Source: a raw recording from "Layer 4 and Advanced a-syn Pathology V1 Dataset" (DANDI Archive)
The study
Preformed fibrils (PFFs) of alpha-synuclein, which seed Lewy-like aggregates, were injected into mouse primary visual cortex (V1). Neuronal calcium was then imaged in vivo: in layer 4 at 3-6 months (Scnn1a-Cre:GCaMP8s mice) and at an advanced stage at 11-13 months (Thy1-jRGECO1a mice).

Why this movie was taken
It is one of many recordings collected to follow activity in V1. It is a spontaneous run, with no visual stimulus stated, from a live Thy1-jRGECO1a mouse 11 months after injection; the file does not say whether it received fibrils or was a control. Two-photon imaging shows jRGECO1a, a red calcium indicator in excitatory neurons that brightens when they fire and does not label aggregates. Left: fluorescence, fixed contrast. Right: same field, dF/F above each pixel's 30th percentile in this clip, 0% (black) to +55% (white); fine speckle is noise and embossed edges are tissue motion. The clip is 59.6 s (150 frames, 0.4 s apart, each averaging 4 raw frames at 10 Hz), cut from raw frames 1850-2449 of 3000. Frames were rigidly aligned (largest shift 4 px) and smoothed in time and space, so brief events are blurred. Bleaching is uncorrected. Scale and orientation are not recorded. The excerpt was not chosen for its content and may be uneventful.

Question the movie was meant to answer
What spontaneous calcium activity, if any, do excitatory neurons in this V1 field show, where and when?

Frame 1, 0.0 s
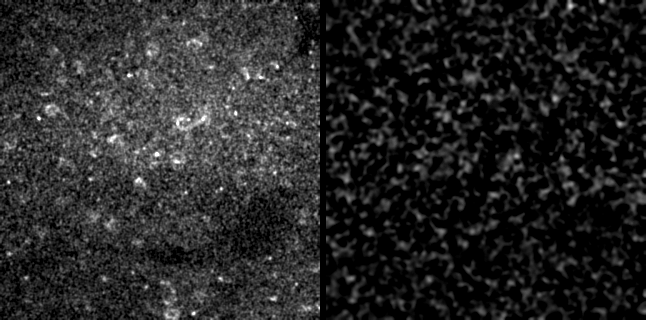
Excitatory neurons of the mouse's primary visual cortex are at work here in a living animal, each filled with the calcium sensor jRGECO1a. When such a neuron fires, voltage-gated channels admit calcium, the sensor binds it and brightens, and the signal fades over hundreds of milliseconds as pumps and buffers clear the ion. Without a stated stimulus, firing would come from recurrent cortical, thalamic and arousal-related input, so the recording probes the circuit's own activity. In other work, alpha-synuclein fibrils seed aggregates that can disturb synapses and excitability, but this mouse's treatment is unknown and the sensor cannot show aggregates.

A sparse set of cell bodies stands out as rings, because the sensor largely stays out of the nucleus, amid a haze of dendrites and axons. The small bright dots may be processes cut in cross-section or sensor accumulated in lysosomes, as reported for jRGECO1a elsewhere. The dim zone below the labelled cells is probably shadowed by a blood vessel.

The population looks quiet now: dF/F is mostly noise, and no neuron shows a clear transient. Two faint patches about the size of a cell body, in the upper and central field, could be weak calcium elevations, but one frame cannot establish that.

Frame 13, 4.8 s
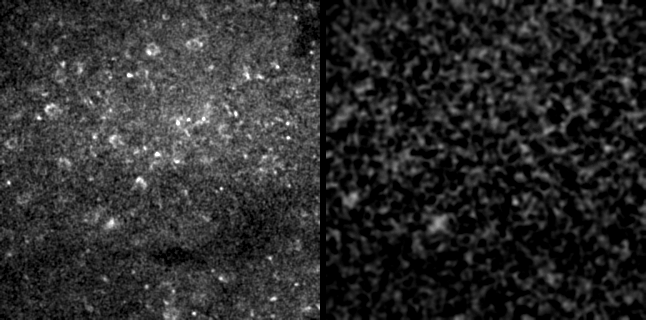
Individual neurons now fire sparsely and mostly at different times. The clearest response comes first: a faint cell body near the top, just right of the midline, raises its jRGECO1a signal by about 40% at 1.2 s and is quiet by 2.4 s, as a short spike burst followed by calcium clearance would give. A second small cell body beside the ring-shaped soma to its right peaks at 1.6 s, overlapping it, so the two may share input or coincide by chance. A faint upper-left cell then brightens alone at 2.8 s, and a compact body near the upper-left corner at 4.0 s; both brighten in fluorescence as well as dF/F, so they are unlikely to be noise.

A cell just above the vessel-like shadow, toward the left, switches on at 4.4 s and is still raised at 4.8 s. A dimmer cell near the left edge is weakly raised from about 0.8 s, fades by 3.2 s and is up again at 4.8 s, probably a second bout of firing.

The upper neuropil is slightly brighter at 4.8 s, perhaps from diffuse input, but the central cells' outlines also change, suggesting a small focus shift.

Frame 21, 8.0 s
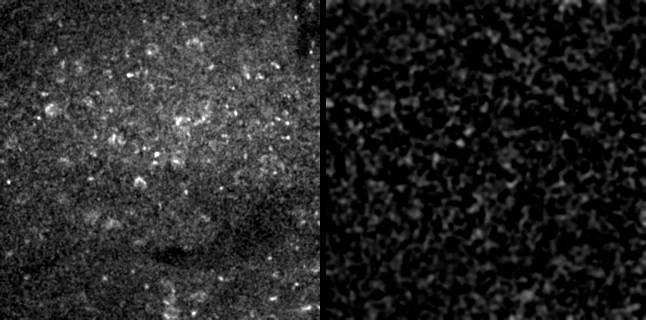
Several neurons become active within about a second of one another, the nearest thing so far to shared recruitment, and the field then falls quiet. The soma above the vessel-like shadow, up since 4.4 s, peaks at 5.6 s; the ring-shaped soma at upper left climbs from 5.2 s to its maximum at 5.6 to 6.0 s; and the faint upper-left cell that fired at 2.8 s responds again at 5.6 s. A faint cell to its right and a patch cut by the top edge are weakly raised too. The two strongest gain about 35 to 40% in jRGECO1a signal.

The upper-left soma has lost half its rise by 6.8 s but keeps a tail to about 8 s. In Thy1-jRGECO1a mice the signal halves in under 0.2 s after a response [PMC6181368], so this tail suggests some continued spiking. The compact body near the upper-left corner fires a second time at 6.4 s, the left-edge cell at 6.8 s, and a faint soma low in the field, right of the midline, weakly at 7.6 s.

The neuropil brightens at 5.2 to 5.6 s, most in the upper field, which suits shared input. However, the small bright dots brighten about as much, so a focus gain may contribute to the weaker patches. Most visible somata stay silent.

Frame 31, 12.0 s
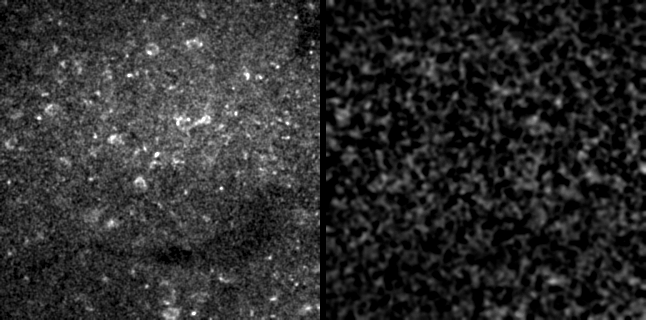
The excitatory population stays mostly silent, with two bottom-edge neurons giving the clearest responses. From 8.4 to 9.2 s no soma rises clearly above the noise, so the earlier run of firing has given way to a lull of a second or more. A small soma near the bottom edge, left of the midline and below the vessel-like shadow, then raises its jRGECO1a signal by about 25% at 10.0 s, holds it at 10.4 s and loses it by 10.8 s. The ring-shaped soma nearer the midline at the bottom edge builds from 10.4 s, peaks at 11.2 to 11.6 s and is back near baseline by 12.0 to 12.4 s. Both stay within visible cell bodies and last about a second, which suits brief spike bursts. The faint upper-left cell that fired at 2.8 and 5.6 s is also weakly raised at 11.6 s.

By 12.0 s dF/F is slightly raised across much of the field without any soma dominating. Weak, shared input to dendrites and axons could do this, but several cells' outlines sharpen or dim at the same time, so a small focus shift is at least as likely.

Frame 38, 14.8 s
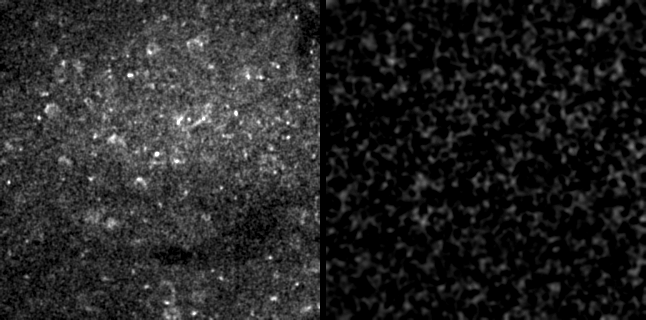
The excitatory neurons enter another lull: no soma produces a convincing transient over these roughly three seconds. A faint cell near the left edge may carry a weak jRGECO1a elevation at 12.0 and 12.4 s that is lost by 12.8 s. A spot at the right margin lasts through 12.8 s and is gone by 13.6 s, but it is cut off by the field edge and cannot be assigned to a cell.

The slight field-wide rise noted at 12.0 s persists to about 12.8 s, then subsides, leaving dF/F lowest at 14.8 s. A fading wave of weak input to the neuropil could explain this. However, the bright central structure changes shape and several somata lose part of their rings by 14.8 s, so tissue drifting through the focal plane probably contributes.

Silent somata do not rule out isolated spikes, which could be lost in this noise, but sustained bursting in the visible cells is unlikely.

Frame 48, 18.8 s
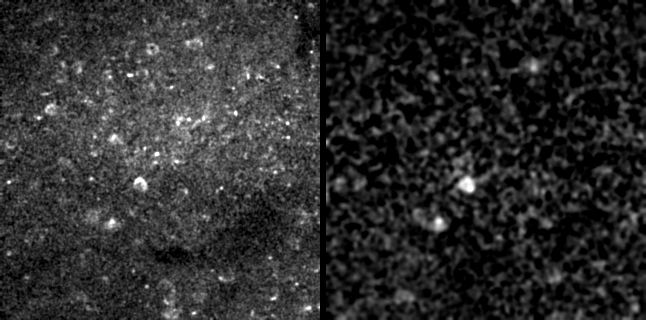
The lull ends as excitatory neurons fire in sequence. A faint soma near the bottom, right of the midline, comes first: its jRGECO1a signal rises at 16.0 s, peaks strongly at 16.4 s, nearly 40% above baseline, and weakens at 16.8 s. It is probably the cell weakly raised at 7.6 s. A compact soma left of centre, quiet at 16.8 s, is strongly bright at 17.6 s, slightly lower at 18.0 s and near baseline in dF/F by 18.8 s, as expected of a short spike burst followed by calcium clearance.

Two somata above the vessel-like shadow, a few cell widths apart and both dark at 18.0 s, then switch on in quick succession. The lower-left one, probably the cell active at 4.4 to 6.0 s, is already clear at 18.4 s, when the other shows only a faint crescent; both are strong at 18.8 s. A weaker spot appears in the upper right field. Shared local or arousal-related input could recruit the pair, or one could excite the other, but chance overlap is possible. Diffuse dF/F also rises and some rings sharpen, so a slight focus shift may contribute to weaker patches; it is unlikely to explain the two strong somatic signals. Most visible cells stay silent.

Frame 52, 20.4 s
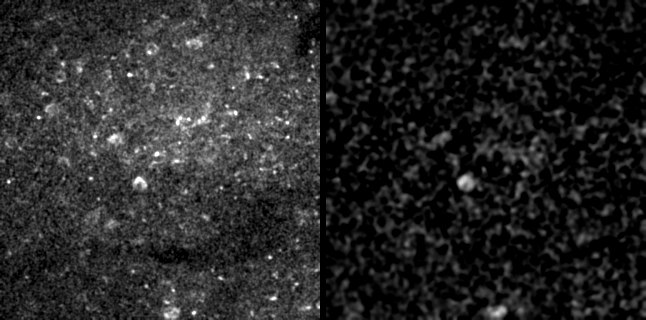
The two neurons that switched on in quick succession by 18.8 s now part ways. The lower-left one fades by 19.2 s and is lost in noise by 19.6 s, as a short spike burst would, while its neighbour peaks at 19.2 s, stays bright through 19.6 s and only weakens over 20.0 and 20.4 s. Calcium persisting this long probably reflects continued spiking rather than slow clearance alone, because in Thy1-jRGECO1a mice the signal halves in under 0.2 s once a response ends [PMC6181368]. The bright crescent around its darker centre places the signal in the cytoplasm. A common input could have triggered both, but their different durations suggest that each cell's own drive or excitability then dominates.

Other neurons join as these fade. A soma near the top, right of the midline, peaks at 19.6 s and is nearly gone by 20.4 s. The bottom-edge soma, probably the one active around 11 s, is up from 19.6 s and still elevated at 20.4 s. Activity is therefore overlapping but staggered, without population-wide synchrony. A faint haze in the central neuropil is too close to noise to interpret.

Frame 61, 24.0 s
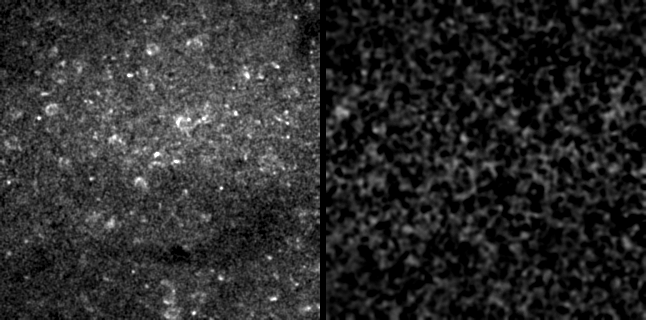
The neurons firing at 20.4 s fade over about the same second and a half, and somatic activity thins out. The soma above the vessel-like shadow declines gradually from its 19.2 s peak: its jRGECO1a signal is still about two-thirds of that at 20.8 s and near baseline by 22.0 s. So slow a fall, in a sensor that halves in under 0.2 s elsewhere [PMC6181368], suits spiking that tapers off rather than stopping at once. The bottom-edge soma holds a plateau to 20.8 s and fades by about 22 s. A third soma, left of centre, is weakly raised from 20.0 to 20.8 s. Such a near-joint ending could mean that shared excitatory drive was withdrawn, though three cells could coincide by chance.

As they fade, a faint cell near the left edge responds at 22.0 s, is indistinct at 22.8 s and is raised again at 23.6 and 24.0 s. The same place brightening twice, in fluorescence as well as dF/F, suits intermittent weak firing. The bright central structure also changes shape by 24.0 s, so a focus shift could contribute to the second rise. No other soma shows a convincing transient from 22.4 to 23.2 s.

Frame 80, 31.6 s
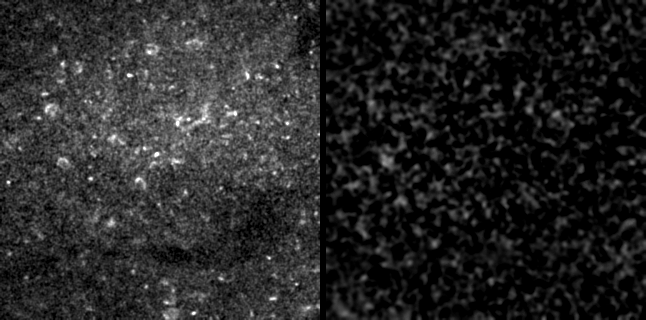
Excitatory firing stays thin for about seven seconds, with isolated weak responses and no sustained bout. A large, faint ring just above the bottom-edge soma raises its jRGECO1a signal by nearly 30% at 24.4 to 24.8 s and is back down by about 25.6 s, as a brief burst would. A small elongated body in the right field brightens for the same moment and could be a dendrite. The left-edge patch at 24.0 s is gone by 25.2 s, so it did not lead to sustained firing. A small spot in the upper right is brief at 27.6 s.

The faint soma near the bottom, right of the midline, strongly active at 16.4 s, fills a cell-body-sized patch at 30.4 s, weaker than before, and is lost by 31.6 s. This fits another short bout in a neuron that fires intermittently.

A ring-shaped soma left of centre is weakly raised from 28.0 to 29.2 s and again at 31.6 s. Its outline also sharpens and dims, so it could be firing weakly or moving into focus.

The upper-right neuropil is diffusely raised at 28.0 s but not at 29.2 s; weak shared input or tissue motion could explain this. Isolated spikes could have been missed, but prolonged bursting across many cells is unlikely.

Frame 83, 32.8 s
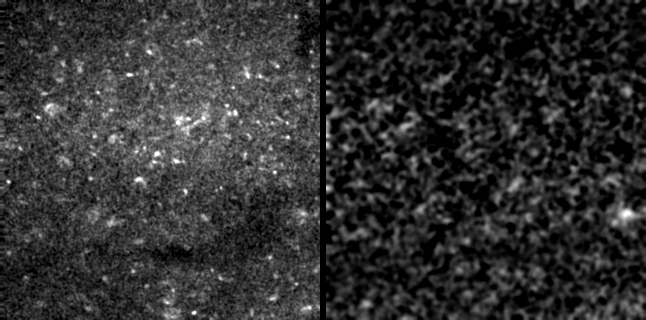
A previously silent excitatory neuron near the right margin, beside the vessel-like shadow, probably begins to fire as the long lull ends. Its jRGECO1a signal is indistinct at 32.0 s, weakly raised at 32.4 s and strong at 32.8 s, nearly 40% above baseline, when a cell-body-sized patch brightens in both fluorescence and dF/F. A rise this strong in one compact place suits calcium entry during a short spike burst; smoothing spreads brief events over neighbouring samples, so the true onset may be sharper than it looks. No decay is visible yet.

Tissue also moves through the focal plane: from 32.4 s the ring-shaped somata at the top and left of centre lose their outlines while dF/F rises across much of the field, most in its right and lower parts. Shared input to the neuropil could add to that diffuse rise, but the lost rings make motion at least as likely. Motion may also help reveal the right-hand cell, though its signal far exceeds its surroundings.

The weak elevation left of centre at 31.6 s is gone by 32.0 s while its ring is still visible, so it was at most a brief, weak response.

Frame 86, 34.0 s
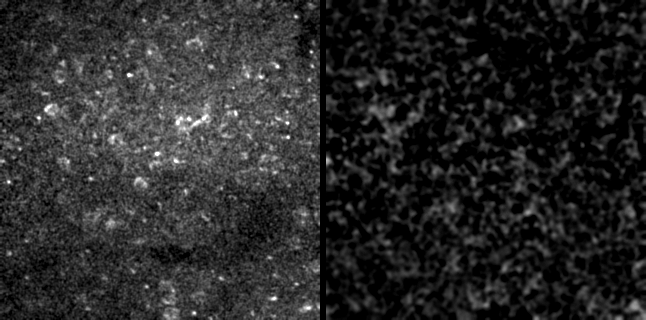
The neuron near the right margin stops firing and clears its calcium, completing a transient of roughly a second. Its jRGECO1a signal is still strong at 33.2 s, slightly weaker than at 32.8 s, then drops to a faint trace by 33.6 s and is not distinct at 34.0 s. Such a quick rise and fall suits a short spike burst followed by extrusion and buffering, without continued spiking.

No other soma joins convincingly. A weak ring-like patch to its upper left, at 33.2 and 33.6 s, is gone by 34.0 s; it could be a small response in a faint cell. An elongated patch right of the midline fades over the same frames and might be a dendrite, but is too close to noise to assign.

The diffuse rise subsides by 34.0 s while the ring-shaped soma near the top is still reduced to a spot, so the tissue has not yet returned to its earlier focus. The field therefore dims before the ring comes back, which means that focus alone does not set the diffuse signal and leaves room for fading neuropil input.

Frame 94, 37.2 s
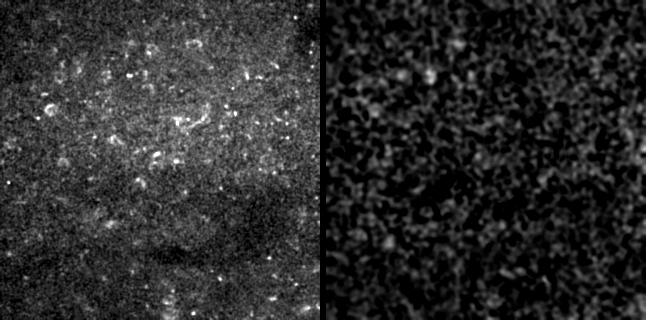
Several excitatory neurons in the upper left of the field fire weakly in a loose cluster lasting about three seconds. The bright ring-shaped soma at far upper left leads: its jRGECO1a signal is highest at 34.4 to 34.8 s, about 25% above baseline, dips by 35.6 s and stays at around 20% to the end of this stretch. A level held this long in a fast sensor suits repeated low-rate spiking more than one burst, although a slow focus change could help hold it up. At 35.2 s the ring-shaped soma near the top, a fainter cell between these two and the left-edge cell are also raised. The top and left-edge cells fade within a sample or two, but the faint cell persists to 36.0 s, probably from further spiking.

Shared local input could explain this grouping in space and time. However, the top soma's ring had been lost since 32.4 s and returns just as its signal rises, so a focus shift may contribute there.

After a dip near 36.4 s, a compact spot returns over the faint cell at 37.2 s. This may start a second bout, but the bright central structure changes shape too, so motion remains possible.

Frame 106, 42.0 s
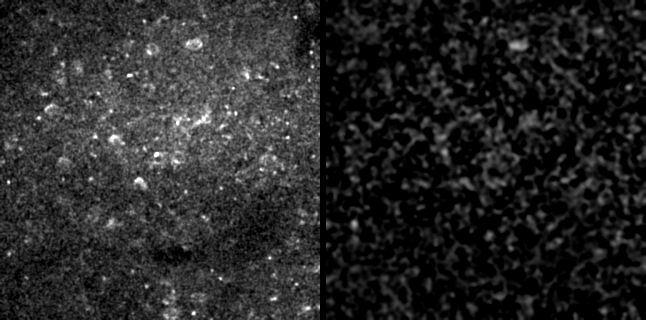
Excitatory neurons fire briefly one after another, fall quiet, and then one cell responds. The compact jRGECO1a signal over the faint upper-left cell peaks by 37.6 s and is gone by 38.0 s, so it did not begin sustained firing. A small soma near the top, left of the midline, weakly raised at 37.2 s, peaks at 38.0 s and fades after 38.4 s.

The strongest event follows at 38.8 s, when the soma at the lower left, just above the vessel-like shadow, brightens by almost 30% and a fainter cell body touching it on the left brightens weakly. The first is probably the cell active at 4.4 to 6.0 s and 18.4 to 19.2 s, so it fires in recurring bouts. Both are indistinct at 38.0 and 39.6 s, as short spike bursts and prompt calcium clearance would give. Shared local input might recruit such neighbours, but the fainter cell's rise is close to noise and one coincidence cannot show it.

From 39.6 to 41.2 s no soma gives a convincing transient. At 42.0 s the ring-shaped soma near the top, right of the midline, probably the one active at 19.6 s, brightens. Its ring also becomes more complete, so a focus shift may contribute to this apparent firing.

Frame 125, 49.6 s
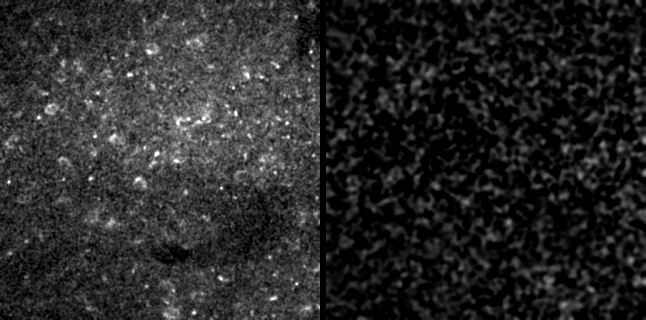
Excitatory neurons keep firing one at a time with quiet gaps between, and two cells that fired before give the clearest responses. The compact soma left of centre, probably the one active at 17.6 s, leads: its jRGECO1a signal is raised at 42.4 s, peaks at 42.8 s about 30% above baseline, and is gone by 44.0 s. dF/F rises in bands at 43.2 s and the central structure changes, so motion may add to neighbouring haze, but the signal in this one cell body fits a short spike burst.

The faint soma near the bottom, right of the midline, probably the one active at 16.4 and 30.4 s, brightens strongly at 48.4 s. It is indistinct at 47.2 and 49.6 s, which again suits a brief burst and prompt calcium clearance. Its recurrence at uneven intervals suggests occasional strong input rather than a regular rhythm.

Other responses are weaker. The top soma's signal is gone by 43.2 s, and a lower-left soma is weakly raised from 43.6 s. The far upper-left ring-shaped soma rises from 46.4 s, peaks at 47.6 s and fades by about 48.4 s, probably another bout of repeated spiking. By 49.6 s no soma stands out, and no moment shows population-wide synchrony.

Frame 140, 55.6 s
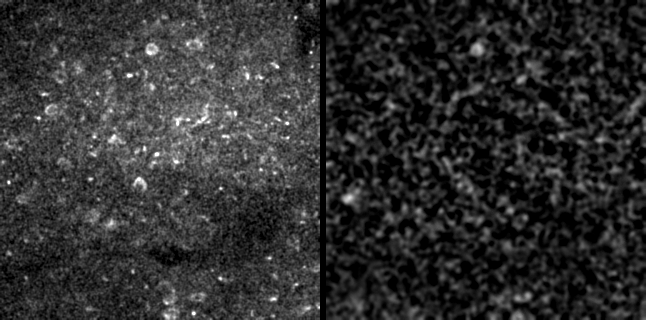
The excitatory population stays quiet for about four seconds, then one neuron fires strongly. From 49.6 to 53.6 s no soma gives a convincing transient, so sustained bursting in the visible cells is unlikely, though isolated spikes could be missed. The ring-shaped soma near the top, just left of the midline, then raises its jRGECO1a signal at 54.4 s, peaks at 54.8 to 55.2 s, more than 40% above baseline, and is already falling at 55.6 s. The brightening fills its cytoplasmic ring while the neighbouring tissue barely changes, which fits calcium entry during a short spike train; it is among the strongest responses of the clip.

As it declines, a faint cell near the left edge, indistinct at 54.4 s, brightens at 55.6 s in both dF/F and fluorescence. Two somata near the bottom edge are weakly raised. Shared input could recruit these distant cells, but the left-edge cell peaks after the top soma, so they are not strictly synchronous. At 55.6 s bright processes look stretched and dF/F rises in streaks, so tissue motion probably adds to the weaker signals. It is less able to explain the compact left-edge response, and most somata remain silent.

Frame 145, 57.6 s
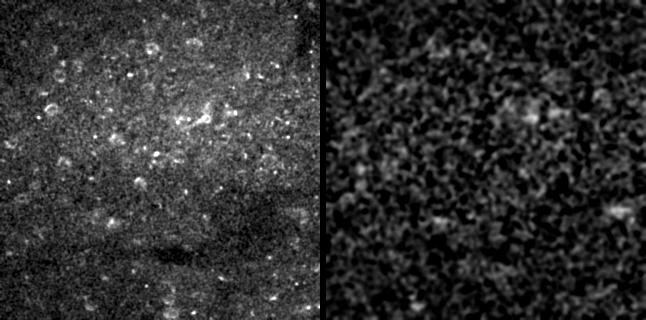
The neurons active at 55.6 s fall silent one by one, and after a brief lull another cell probably starts to fire. The top soma's jRGECO1a signal, falling since 55.2 s, is gone by 56.0 s; a strong rise and fall within about two seconds in one cell body supports a short spike train followed by calcium clearance. The left-edge cell stays raised at 56.0 s, is faint at 56.4 s and nearly lost by 56.8 s, a decay over about a second that also supports real spiking.

No soma is convincing at 56.8 s. A patch near the right margin, beside the vessel-like shadow, then appears at 57.2 s and is stronger at 57.6 s, with matching fluorescence. It overlaps the neuron active at 32.8 s but is centred slightly to its left, so it could be that cell again or a close neighbour; no decay is visible yet. The lower-left soma just above the shadow is weakly raised at 57.6 s, and two small spots near the left edge at 57.2 s quickly weaken.

The central structure and surrounding neuropil also brighten by 57.6 s, when the whole field is at its brightest. Local dendritic or axonal input could do this, but the structure changes shape again, so tissue motion is at least as likely.

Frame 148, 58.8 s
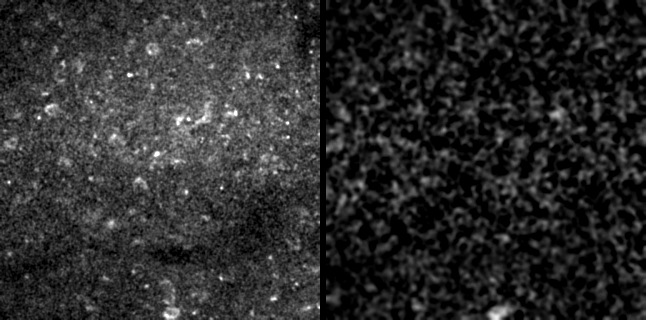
Single neurons keep firing in turn as the clip nears its end. The patch near the right margin has lost its jRGECO1a signal by 58.0 to 58.4 s, after being raised at 57.2 and 57.6 s, so this response too is brief, as a short burst followed by calcium clearance would be. A small soma near the bottom edge, left of the midline, probably the one active at 10.0 s, is already raised at 57.6 s, peaks at 58.0 s more than 40% above baseline, is still up at 58.4 s and has lost more than half of its signal by 58.8 s.

The ring-shaped soma several cell widths to its right along the bottom edge then switches on. Indistinct in dF/F at 58.4 s, it is strong at 58.8 s with a brighter cytoplasmic ring. It is probably the cell active around 11 and 20 s. Several other rings dim meanwhile, so a general focus gain is an unlikely cause. The same two cells also fired in this order at 10.0 and 11.2 s, which could reflect coupling or common input, but two repeats are too few to exclude chance.

The central signal disappears by 58.4 s as the structure changes shape, which favours tissue motion.

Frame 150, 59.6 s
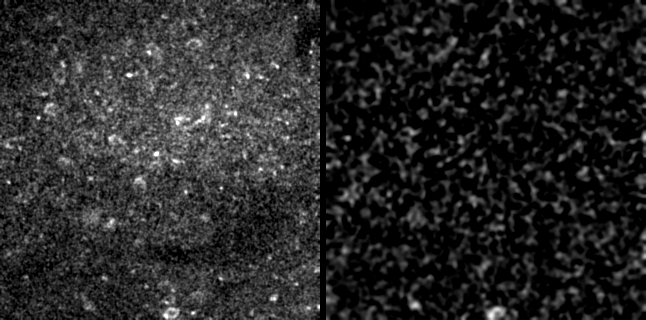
The ring-shaped soma at the bottom edge keeps its calcium high as the clip ends, while the rest of the population stays almost silent. Its jRGECO1a signal is strong at 58.8 s, strongest at 59.2 s, almost 50% above baseline, and lower at 59.6 s, with the cytoplasm bright around a darker nucleus. A signal held for nearly a second suggests several spikes, but its full decay is not seen, so continued firing cannot be separated from slow clearance.

The small soma to its left, mostly faded at 58.8 s, shows a compact spot again at 59.6 s, which may be renewed firing. A faint cell at lower left is also slightly raised, but noise is coarser in this last frame, so neither is certain.

Across the minute, excitatory neurons fire sparsely in brief bouts, and several cells recur. The nearest approach to joint activity, around 5.6 s, involved only a handful of somata, so no event engaged the whole population. Without the treatment group, this pattern cannot be linked to alpha-synuclein pathology.

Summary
Excitatory neurons in V1 report firing through jRGECO1a, which brightens as spikes admit calcium and dims as pumps and buffers clear it. With no stimulus stated, recurrent, thalamic and arousal-related inputs probably drive them. Over the minute, neurons fired sparsely, separated by lulls. Two somata near the top responded at 1.2-1.6 s and a faint upper-left cell at 2.8 s. Around 5.6 s a handful of somata overlapped, led by an upper-left ring-shaped soma and one above the vessel-like shadow. Two bottom-edge somata fired in turn at 10.0 and 11.2-11.6 s. After a lull, a low soma fired at 16.4 s and a soma left of centre at 17.6 s. Two somata above the shadow followed at 18.4 and 18.8 s; one faded by 19.6 s, the other only by about 22 s. A quieter stretch had weak responses at 22.0, 24.4 and 30.4 s and ended with a strong one near the right margin at 32.8 s. Upper-left activity came at 34.4-37.6 s, then single cells at 38.8, 42.8 and 48.4 s. The top ring-shaped soma fired strongly at 54.8-55.2 s, and the two bottom-edge somata again from 58.0 s to the end. Tissue motion probably contributed to several diffuse rises.

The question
The movie answers this partly. Excitatory neurons show sparse somatic calcium transients of about 20 to 50%, mostly lasting about a second and occasionally two or more, scattered across the field. The clearest are at 1.2, 5.6-6.0, 16.4, 17.6, 18.8-20.8, 32.8, 38.8, 42.8, 48.4, 54.8, 58.0 and 59.2 s; 12.4-15.2 s and 49.6-53.6 s were lulls. No population-wide event was evident. This clip is sparse: a run from the same mouse at 11 months gave about three times as many events by the same measure, and one from another mouse about four times, though both were brighter and easier to read. Noise, smoothing and motion leave weak responses, isolated spikes and neuropil activity unresolved, so silent cells may not be truly silent. The unknown treatment prevents any conclusion about alpha-synuclein.

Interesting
First, a few neurons seem to fire repeatedly while most stay silent: a soma low in the field, right of the midline, at 16.4, 30.4 and 48.4 s; the lower-left soma above the shadow at 4.4-6.0, 18.4 and 38.8 s; the compact soma left of centre at 17.6 and 42.8 s; and the bottom-edge ring at about 11, 20 and 59 s. This could mean uneven excitability or input. Confidence is moderate to high for this clip; motion-corrected traces of all 3000 frames, with cells matched across sessions, would test whether it lasts.

Second, about five somata overlapped at 5.6-6.0 s with a brighter upper-field neuropil, slightly more than shuffled traces usually give, and two somata above the shadow started within half a second of each other at 18.4-18.8 s but differed in duration. Shared input followed by cell-specific drive could explain this. Confidence is low, because cells were picked for their activity and a focus change could add to weak ones; comparing pairwise correlation against distance with time-shuffled data, using neuropil-subtracted traces, would help.

Third, many small bright dots persist from 0.0 to 59.6 s without clear transients. They could be sensor in lysosomes, as reported for these transgenic lines [PMC6181368] and shown with LAMP-1 in virally labelled V1 [PMC4846379], or resting processes. Confidence is low to moderate; LAMP-1 staining and z-stacks could distinguish them.

